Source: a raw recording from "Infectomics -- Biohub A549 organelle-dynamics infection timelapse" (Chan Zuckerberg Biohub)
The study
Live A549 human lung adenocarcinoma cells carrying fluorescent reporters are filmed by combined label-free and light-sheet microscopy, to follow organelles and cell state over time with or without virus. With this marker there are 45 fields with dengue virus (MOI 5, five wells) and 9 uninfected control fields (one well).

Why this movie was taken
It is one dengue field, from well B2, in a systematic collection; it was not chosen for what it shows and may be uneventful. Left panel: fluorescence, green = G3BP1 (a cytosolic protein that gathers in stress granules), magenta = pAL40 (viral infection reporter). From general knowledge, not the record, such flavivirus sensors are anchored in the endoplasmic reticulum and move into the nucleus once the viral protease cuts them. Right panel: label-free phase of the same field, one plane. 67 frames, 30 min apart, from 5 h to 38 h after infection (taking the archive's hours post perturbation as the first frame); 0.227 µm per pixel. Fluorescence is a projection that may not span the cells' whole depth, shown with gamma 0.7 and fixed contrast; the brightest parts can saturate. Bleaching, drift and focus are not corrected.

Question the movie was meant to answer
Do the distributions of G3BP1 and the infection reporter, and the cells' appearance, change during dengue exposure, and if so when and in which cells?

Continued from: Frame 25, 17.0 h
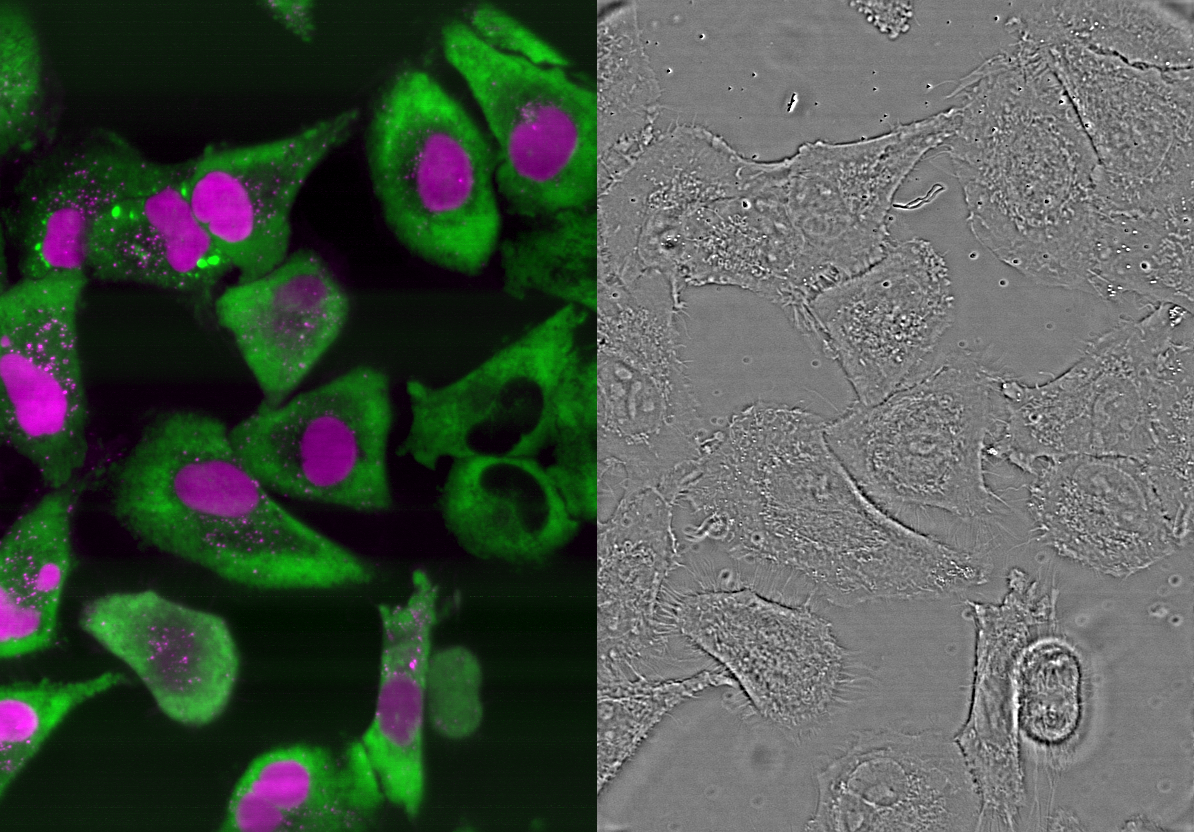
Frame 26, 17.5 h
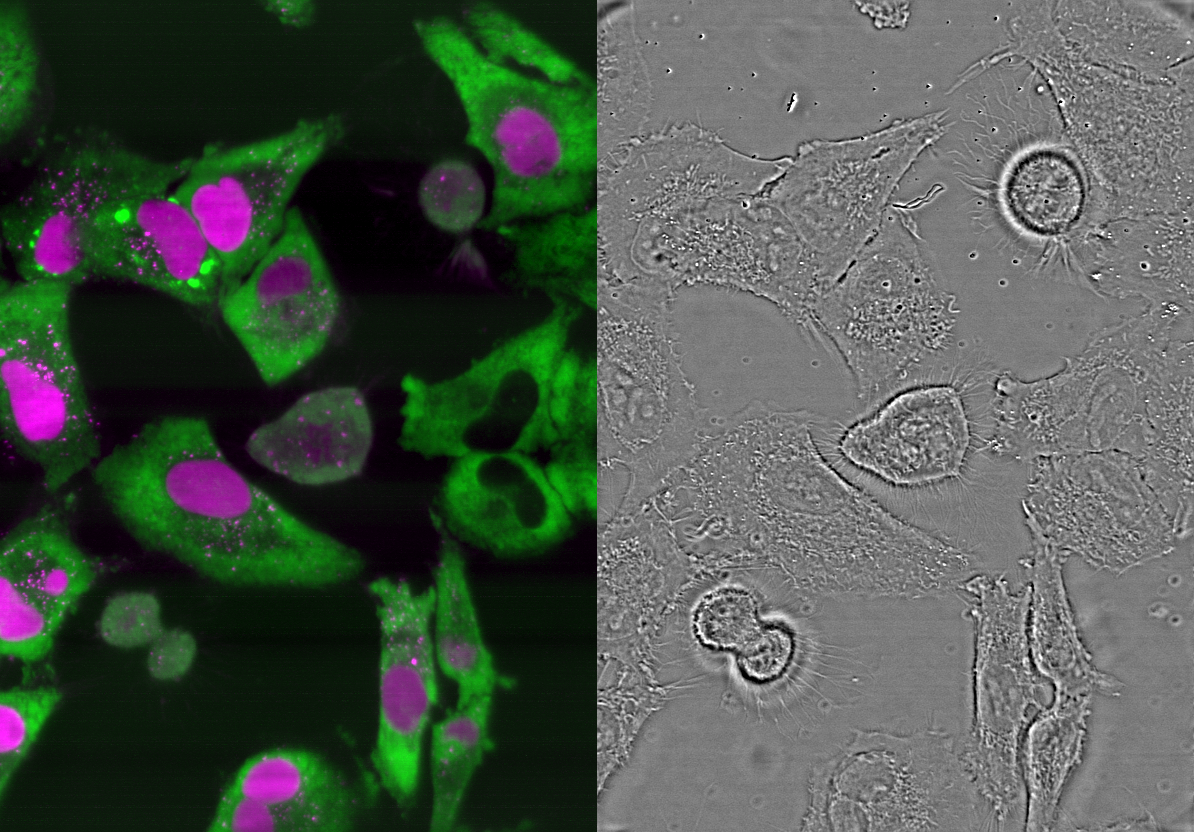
Cell division dominates this half hour, even in cells with strong nuclear pAL40. The cell below the central pair, whose envelope had broken down by 17.0 h, has now pinched into two joined halves, confirming mitosis. The spindle-shaped cell's division has also resolved into two respreading daughters, whose nuclei already concentrate pAL40 again.

The former right-edge cell, now beside the uppermost cell and away from the edge, and the right-hand member of the central pair lose their nuclear pAL40 outline as they retract. The first is a smooth sphere held by retraction fibres; the second is partly rounded. Both are probably entering mitosis, though only division would exclude injury. Their dimmer G3BP1 may reflect height beyond the imaged depth rather than protein loss. Nuclear sensor does not by itself mark cell-cycle arrest, unless background cleavage produced it.

Both stress-granule cells keep their condensates. In the first responder, neighbouring granules give way to a larger one, consistent with continued fusion. Its sister's nucleus becomes notched but its G3BP1 remains diffuse, so nuclear deformation still does not predict granules.

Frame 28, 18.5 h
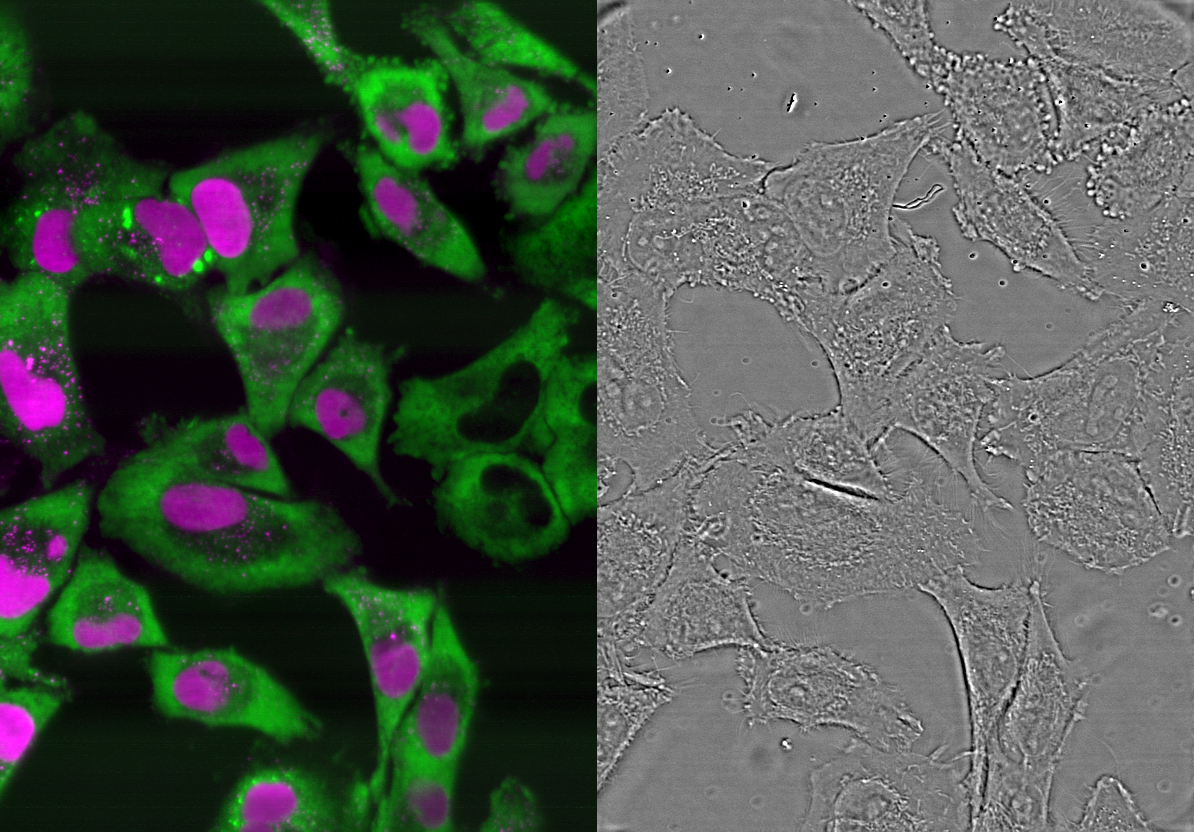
Both rounded cells were in mitosis: by 18.0 h the former right-edge cell and the right-hand member of the central pair have each split into two ruffled or blebbing daughters. The uppermost cell divides even faster, from flat with an intact nucleus at 17.5 h, to rounded with a central line in phase, probably the metaphase plate, to two daughters at 18.5 h. All these daughters again concentrate pAL40 in re-formed nuclei, so cleaved sensor is compatible with completing division. Each mitosis also resets its distribution, so nuclear signal just afterward reports re-import as well as protease activity.

As the daughters flatten, G3BP1 brightness recovers within about half an hour to an hour, supporting rounding rather than protein loss as the cause of its dimming. None forms visible granules. The first responder retains its condensates, while the second keeps only small ones, perhaps because they are partly dissolving. The first responder's sister loses its nuclear notch, favouring reversible mechanical strain over lasting injury.

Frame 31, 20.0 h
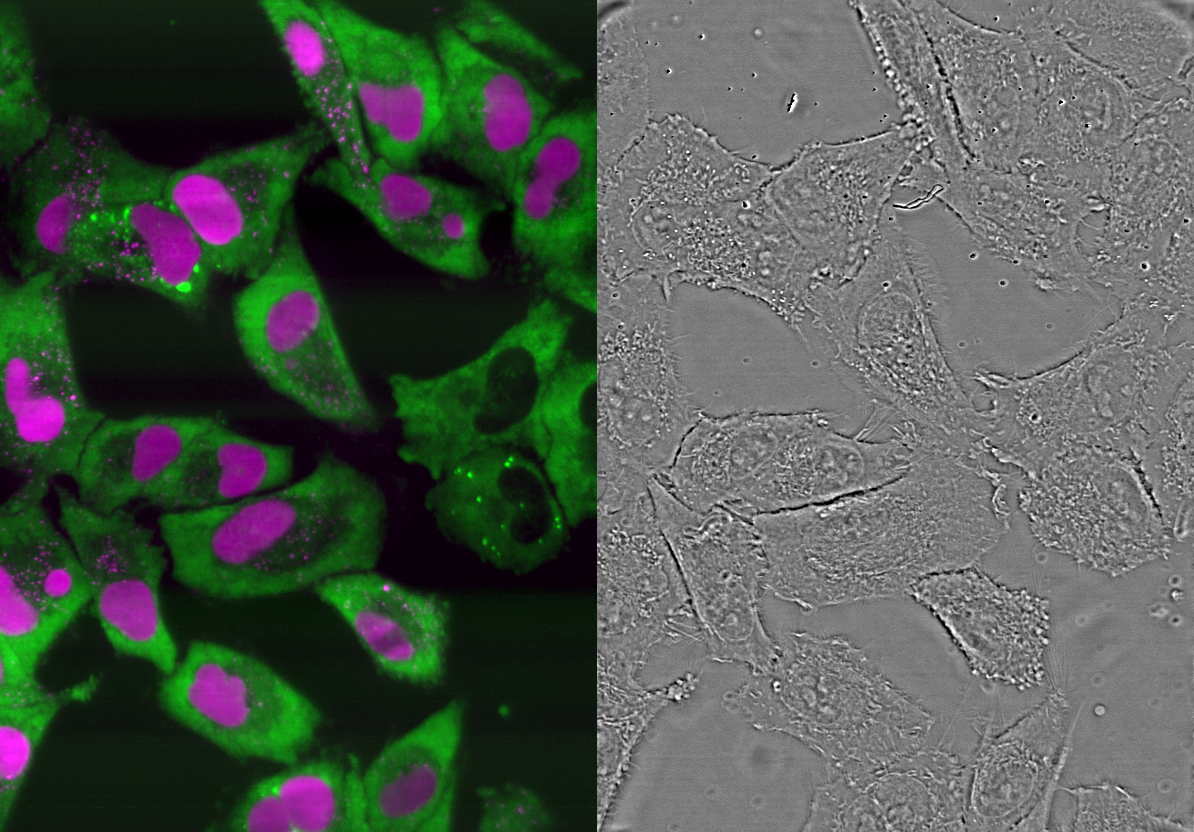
A third stress response now begins in a cell with almost no visible pAL40. This is the lower of the two adjoining G3BP1-rich cells, probably one of the daughters from the 10 h division. Its G3BP1 is diffuse at 19.0 h, but by 19.5 h several granules surround the nucleus and the remaining cytoplasm is dimmer, consistent with G3BP1 moving from the dissolved pool into condensates. The granules persist at 20.0 h, while its neighbour stays granule-free, which again argues for a cell-specific trigger. Nuclear sensor therefore does not always precede condensation; too little reporter could hide infection here, but a non-viral stress is equally possible.

The second responder loses its remaining granules, so its condensates can disassemble, probably as translation recovers. The first responder keeps large condensates beside its sister and regains several small ones across the nucleus, so its stress response continues with renewed assembly or granule breakup rather than coarsening alone. Most strongly pAL40-positive nuclei still lack accompanying granules.

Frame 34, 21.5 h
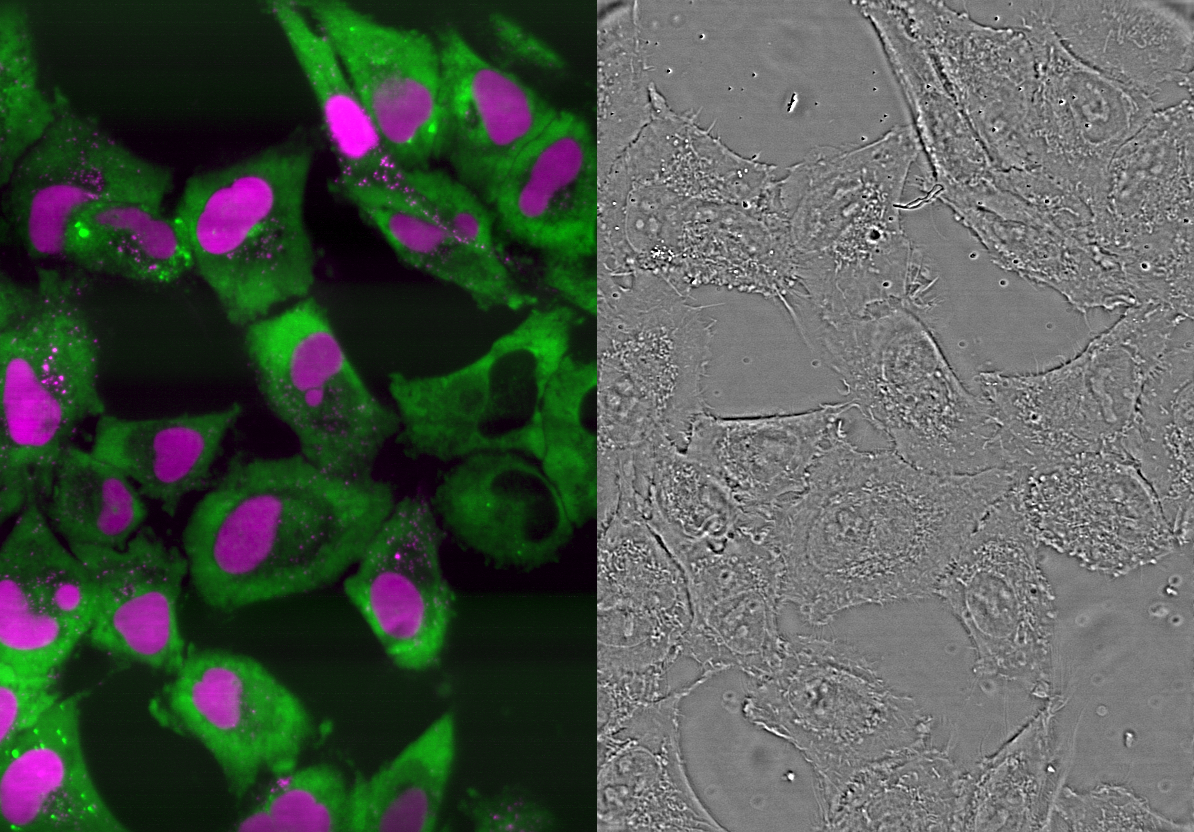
Stress granules now behave as reversible pulses in several cells. The first responder's sister, strongly pAL40-positive but granule-free for hours, assembles many G3BP1 granules around its nucleus by 20.5 h, keeps fewer at 21.0 h, and is essentially diffuse again by 21.5 h. The G3BP1-rich third responder loses its granules over the same period. Such quick clearance suggests translation restarting, perhaps through GADD34-directed dephosphorylation of eIF2α, or viral suppression of granules; neither is visible. The first responder does not clear: it contracts from its sister, its nucleus narrows, and its granules gather along their border.

New granules also appear beside the nucleus of a cell near the top from 20.5 h, and in the bottom-left cell by 21.0 h. Both already had nuclear pAL40, so that order recurs more often, though most positive cells remain granule-free.

Below the sister lies the once-compact neighbour, a late sensor responder whose nuclear pAL40 stayed low to 15 h and rose about threefold by 19 h. It now develops a round pAL40-filled body against its nucleus, either a nuclear bleb or a micronucleus filling with sensor.

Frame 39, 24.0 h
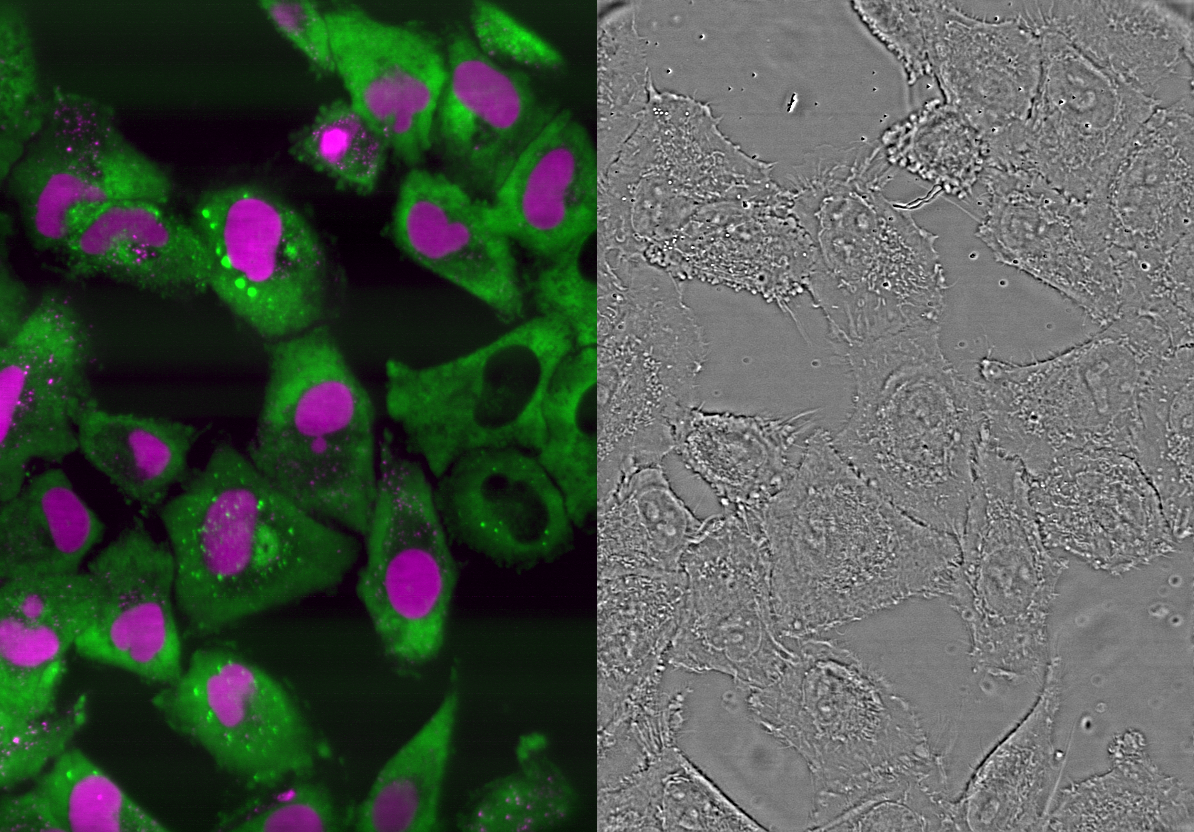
Stress granules now return in cells that had cleared them, so the translation block is probably cycling. The first responder's sister, diffuse at 21.5–22.0 h, fills with G3BP1 granules by 22.5 h, roughly 2 h after its first burst, and these give way to fewer, larger ones near the nucleus. The pAL40-poor third responder regains small granules from 22.5 h. In interferon-treated hepatitis C-infected cells, granules assemble and dissolve repeatedly as GADD34 reverses eIF2α phosphorylation (PMC4996823); here that mechanism is a guess, and the third responder's trigger remains unclear. The first responder's large condensates become smaller and more scattered, suggesting breakup or turnover.

The large cell below the bleb-bearing cell condenses G3BP1 by 23.5 h, and the cell below it by 24.0 h. Both had nuclear pAL40 beforehand. In the large cell a second kind of G3BP1 structure also forms: a faint ring beside the nucleus at 23.0 h, dense by 24.0 h. A broader dense patch beside a nucleus near the top strengthens from about 22 h with no granules around it.

The slender, intensely pAL40-positive cell near the top rounds at 22.0 h and becomes two daughters, so strong sensor still permits division. The lower daughter remains blebbed and compact at 24.0 h, respreading slowly, perhaps from injury.

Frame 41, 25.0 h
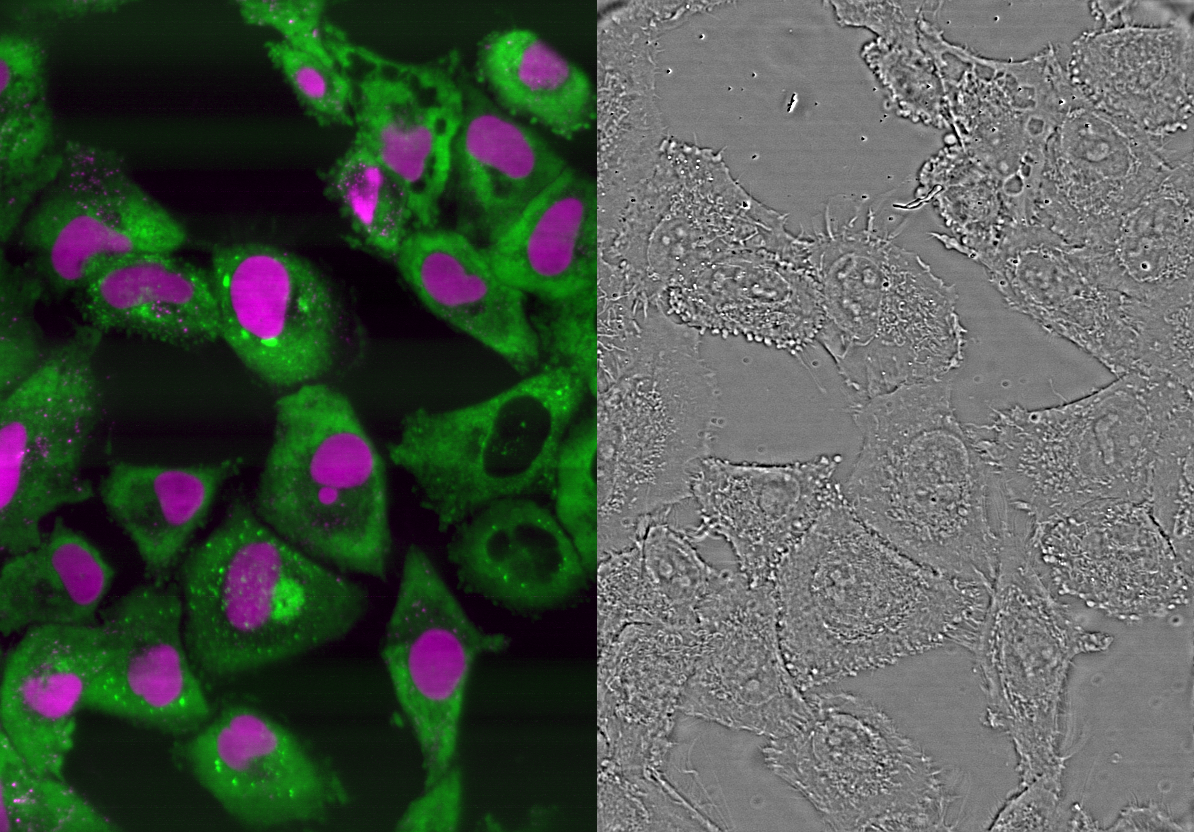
A cell near the top, beside the blebbing lower daughter, suddenly fills with vacuoles, the first large vacuolation in a spread cell here. It is smooth at 24.5 h; by 25.0 h round, G3BP1-free compartments perforate its cytoplasm, matched by phase-visible vacuoles, and its edges pull in. Its nucleus still holds pAL40, so the envelope has not failed. Swollen ER or macropinosomes could produce this; in Zika infection, ER stress can produce extensive ER-derived vacuoles (PMC6971992), but here the vacuoles' origin is unseen. The whole plate also shifted at about this time, uninfected wells included, so a brief physical disturbance could have contributed. The blebbing daughter stays compact with a distorted nucleus, a separate sign of possible injury.

Granules also spread. The upper G3BP1-rich cell, the third responder's neighbour, forms small ones by 25.0 h with almost no pAL40, again without a visible sensor warning. The first responder's sister keeps fewer, partly clearing its second burst. In the large cell below, a ring-like G3BP1 patch beside the nucleus becomes denser while small granules persist, perhaps around a replication-associated or centrosomal membrane zone.

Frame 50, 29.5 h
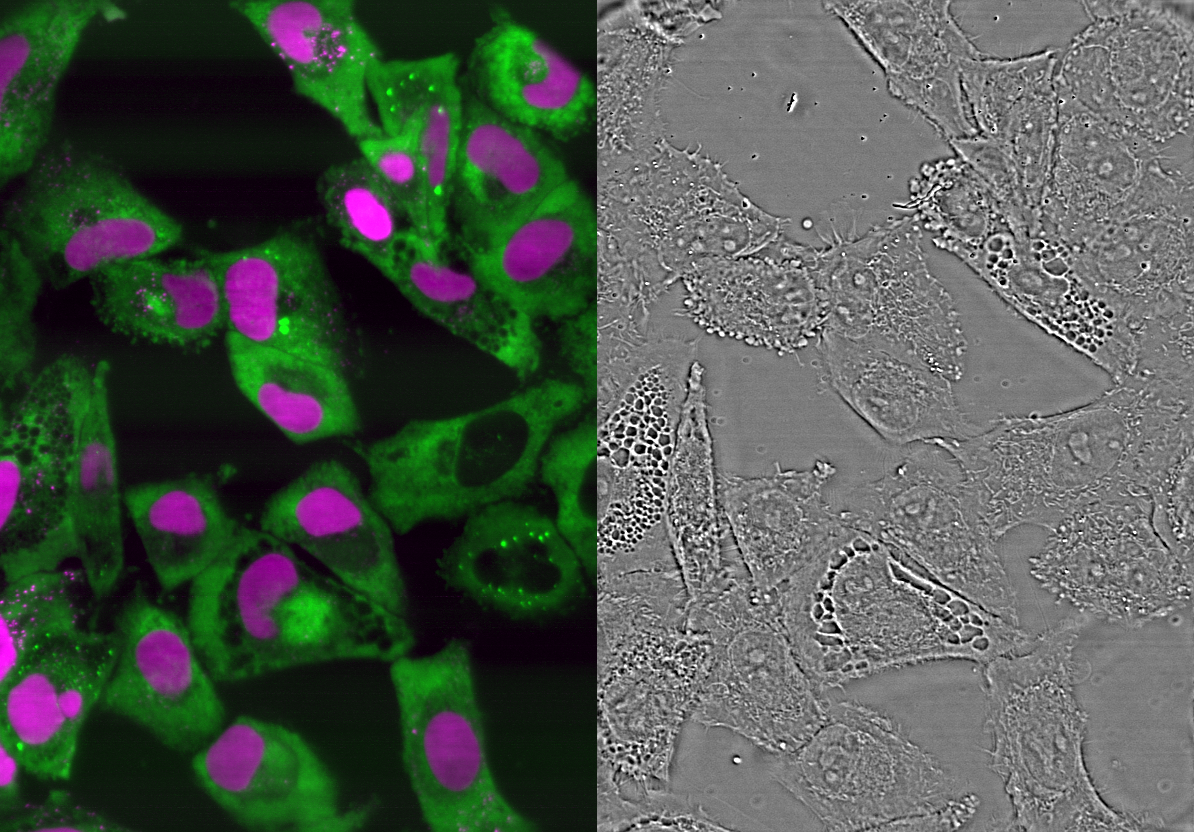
Vacuolation proves to be a mostly reversible pulse that passes asynchronously between cells. The first vacuolated cell is largely smooth again by 26.0 h, and from about 27.0 h it holds G3BP1 granules, so there swelling came before condensation. Others follow: its neighbour toward the upper right vacuolates at 26.5–27.5 h and clears by about 28.0 h, and the bottom cell, vacuolated at 28.0–28.5 h, nearly clears by 29.5 h. The left-edge cell, the cell below the blebbing daughter and the large ring-bearing cell are now full of G3BP1-free vacuoles. Transient ER swelling or macropinosome filling could explain this; its link to dengue is a guess, and these nuclei still retain pAL40.

One cell recovers less well. A cell beside the left-edge cell fills with vacuoles at 27.5–28.5 h while its nuclear pAL40 drops sharply, then narrows into a slender shape and shows a few small granules by 29.0–29.5 h.

In the ring-bearing cell, small granules dissolve by about 28 h, before vacuoles appear, while the juxtanuclear G3BP1 patch persists and the nucleus curves around it. The patch therefore behaves differently from ordinary stress granules.

The bleb-bearing cell divides by 27.0 h, and neither daughter shows the extra pAL40 body, so mitosis probably reabsorbed it.

